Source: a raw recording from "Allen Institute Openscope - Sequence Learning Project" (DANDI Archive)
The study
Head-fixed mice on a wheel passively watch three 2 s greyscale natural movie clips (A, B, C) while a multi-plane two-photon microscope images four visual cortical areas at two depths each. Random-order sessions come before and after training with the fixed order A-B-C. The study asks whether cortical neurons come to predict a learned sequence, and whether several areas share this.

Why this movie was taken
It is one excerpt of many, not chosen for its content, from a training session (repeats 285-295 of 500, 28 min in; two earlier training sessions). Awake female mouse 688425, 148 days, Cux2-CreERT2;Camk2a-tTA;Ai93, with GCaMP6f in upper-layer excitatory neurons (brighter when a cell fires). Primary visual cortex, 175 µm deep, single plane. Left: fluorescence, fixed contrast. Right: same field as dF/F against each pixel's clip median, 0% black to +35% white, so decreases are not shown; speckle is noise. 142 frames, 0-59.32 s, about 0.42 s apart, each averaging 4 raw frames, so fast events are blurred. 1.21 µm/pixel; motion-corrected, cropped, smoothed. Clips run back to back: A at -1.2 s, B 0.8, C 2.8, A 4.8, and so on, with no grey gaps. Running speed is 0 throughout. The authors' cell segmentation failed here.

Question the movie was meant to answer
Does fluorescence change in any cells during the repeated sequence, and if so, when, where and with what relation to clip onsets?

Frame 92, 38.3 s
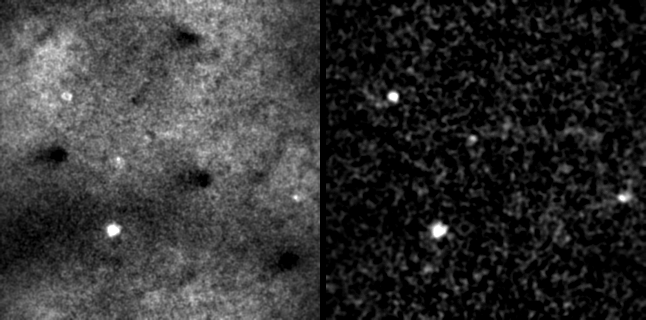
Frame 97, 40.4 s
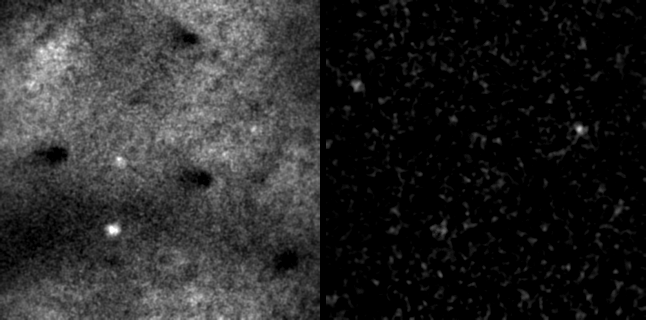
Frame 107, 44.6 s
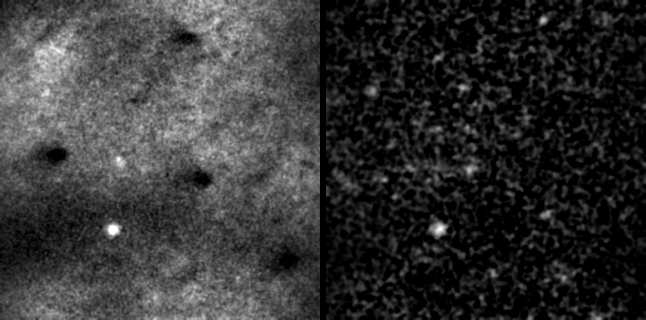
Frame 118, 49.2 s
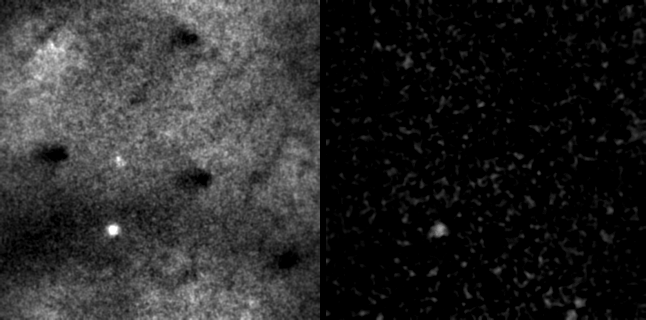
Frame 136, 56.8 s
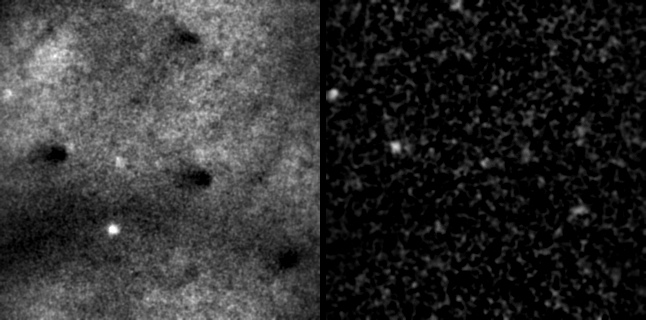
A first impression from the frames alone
A slow change from about 36 s: the lower steady cell has its longest bursts while clip-change cells weaken and mid-clip cells stay strong. The lower steady cell's longest events (37.4-39.5, 42.9-45.4, 46.7-49.2 s, then 54.7-55.1 s) fall in the stretch where the C-to-A cell misses three cycles, the late-C cell is silent and the B-to-C pair fades after the single strong flash at 39.1 s. In the same stretch the late-A cell (48.4, 54.3 s), mid-B cell (49.6, 55.5 s), late-B cell (50.5 s) and early-C cells (51.3 s) are strong. By 58-59 s the steady cell looks dimmer and the C-to-A pair is back. Uniform arousal loss or bleaching would weaken all groups alike, so this selective loss is unexplained. Possible causes are a gaze shift sparing some receptive fields, a state change favouring direct visual drive over contextual input, or coincidence. It is one slow episode, so the effective sample is one.

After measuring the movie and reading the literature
Cells tied to one sequence moment fall silent
In one minute of a repeating movie sequence, six visual-cortex neurons tied to the sequence's end almost all stopped responding for about three repeats and four then responded again, but the bright neuron said to rise at that moment had been brightening since about 6 s, and clip-change cells as a class did not differ from the others.

The tests that would settle this, eye and pupil traces and the full 50-minute session, could not be run. Of the three parts of the observation, two fail.

The bright cell has its largest bursts at 37.4 and 46.7 s on an unsaturated ring, but nothing begins at 36 s: its level climbs from the start, with bursts from about 11 s. The dF/F panel uses the clip median as zero, hiding early bursts and exposing late ones, and the core clips in 86 of 142 frames. So display and a 59 s excerpt did shape this part. They cannot produce the missing responses of other cells, which are measured in the left panel. Averaging four raw frames does blur timing, so B-to-C and early-C cells, one or two frames apart, cannot be treated as two classes.

Clip-change cells as a class do not differ from mid-clip cells (p=0.15-0.34). Mid-clip cells also fail: only 2 of 18 locked cells respond in the cycle from 41.5 s.

What survives is narrower. Of six cells peaking from late C to C-to-A, those responding at successive repeats number 3, 3, 4, 5, 3, 4, 1, 0, 0, 4. Five of six are silent through the repeats near 40, 46 and 52 s; four of six respond at 58-59 s. Of the other 12, six respond in the cycle from 47.5 s. Allowing for window choice this contrast has p=0.008-0.037, and the six cohere (p<=0.002). Against it: the group was named after viewing, an unbiased scan of phase arcs gives p=0.21-0.26, there is no dominant component, a general gain change is borderline (p=0.05-0.10), and it did not repeat in the same field three days earlier, though only three such cells were found there (p=0.70-0.87).

A link with the bright cell is not established: rho=-0.44, p=0.20 with these cells and -0.56, p=0.09 with all others, so it does not pick out the failing group. Both are negative, and ten cycles cannot exclude a modest link. Three days earlier the bright cell was flat while locked cells still skipped cycles.

My first analysis misaligned cycles across the C-to-A change; a check corrects it and changed my reading in both directions.

Nearest known work is PMC8397750, where neurons sharing a movie moment share gain changes across trials and weeks. What may be new is only a three-repeat silence in one group. Gaze shift, a brief arousal dip and chance remain open; the cause is untested.

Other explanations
1. Gaze shift or partial eye closure removing what late-C cells see (about 20%, a possible cause of part 2). For: cells at one sequence moment fail together, and 4 of 6 respond at 58-59 s. Against: other cells respond in 6 of 12 cases in two of the same cycles. The neuropil time pattern was typical at 40.9 s (0.68) but atypical at 46.9 s (0.09), and also low at 16.8 s (0.22) when these cells fired well. No eye or pupil trace was available here: untested.
2. Brief arousal dip affecting all cells (about 20% for part of the loss). For: only 2 of 18 locked cells respond in the cycle from 41.5 s; shared gain p=0.05-0.10. Against: the other cells recover to 6 of 12 in the next cycle while the group stays at 0 of 6. Running is 0 throughout.
3. Pure chance in unreliable responses (about 25%). For: post hoc group, arc scan p=0.21-0.26, no repeat in the other movie. Against: group tests p<=0.037.
4. State change favouring direct drive over sequence context (about 3%). Against: boundary versus mid p=0.15-0.34; B-to-C and early-C cells peak within one or two 0.42 s frames of one another but were put in opposite groups; nothing here isolates contextual drive.
5. Bleaching, focus or motion (about 2%). Against: flat global signal, steady upper cell, residual motion under 0.1 px, return at 58-59 s.
Rivals 1-3 concern only part 2 and can overlap.

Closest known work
Nearest: PMC8397750 (opened). Mouse V1 natural-movie responses are sparse, precisely timed episodes, and components shared by neurons active at the same movie moment change gain across trials and weeks. Same: cells of one moment sharing a gain. Differs: no learned order, emphasis on weeks. Left as new here: at most a three-repeat (about 18 s) silence in one group of 6 cells.
PMC8397766 (opened): natural-movie responses drift across sessions; eye movement and pupil did not explain it. Same question of gaze and arousal; differs in timescale.
PMC10849505 (opened): passive sequence learning in V1 layer 2/3, with slow drift within a session and more cells active at element onsets and just before transitions after training. Differs: gratings, grey gaps; the passages read report no selective failure of transition cells.
PMC9731438 (search abstract only, not opened): natural-movie representations change with repeats across days.

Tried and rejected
Earlier cycle tests numbered cycles so that cells just before and just after the C-to-A change were compared one repeat apart. Redone in real time: the boundary-versus-mid p=0.02 of a check disappears (0.15-0.34) and the late-C/C-to-A effect strengthens. Persistence in rec_16014872 (p=0.03) also did not survive. The reader's 5-versus-5 grouping gave window-scan p=0.087, and 9% of random splits did as well (old alignment). Steady cell against the reader's boundary group gave rho=-0.68, p=0.04 (old alignment); the realigned test with the late-C/C-to-A group gives -0.44, p=0.20. A sparse deconvolution of the bright cell over-penalised spikes and is discarded. Not possible here: full session, pupil and eye traces.

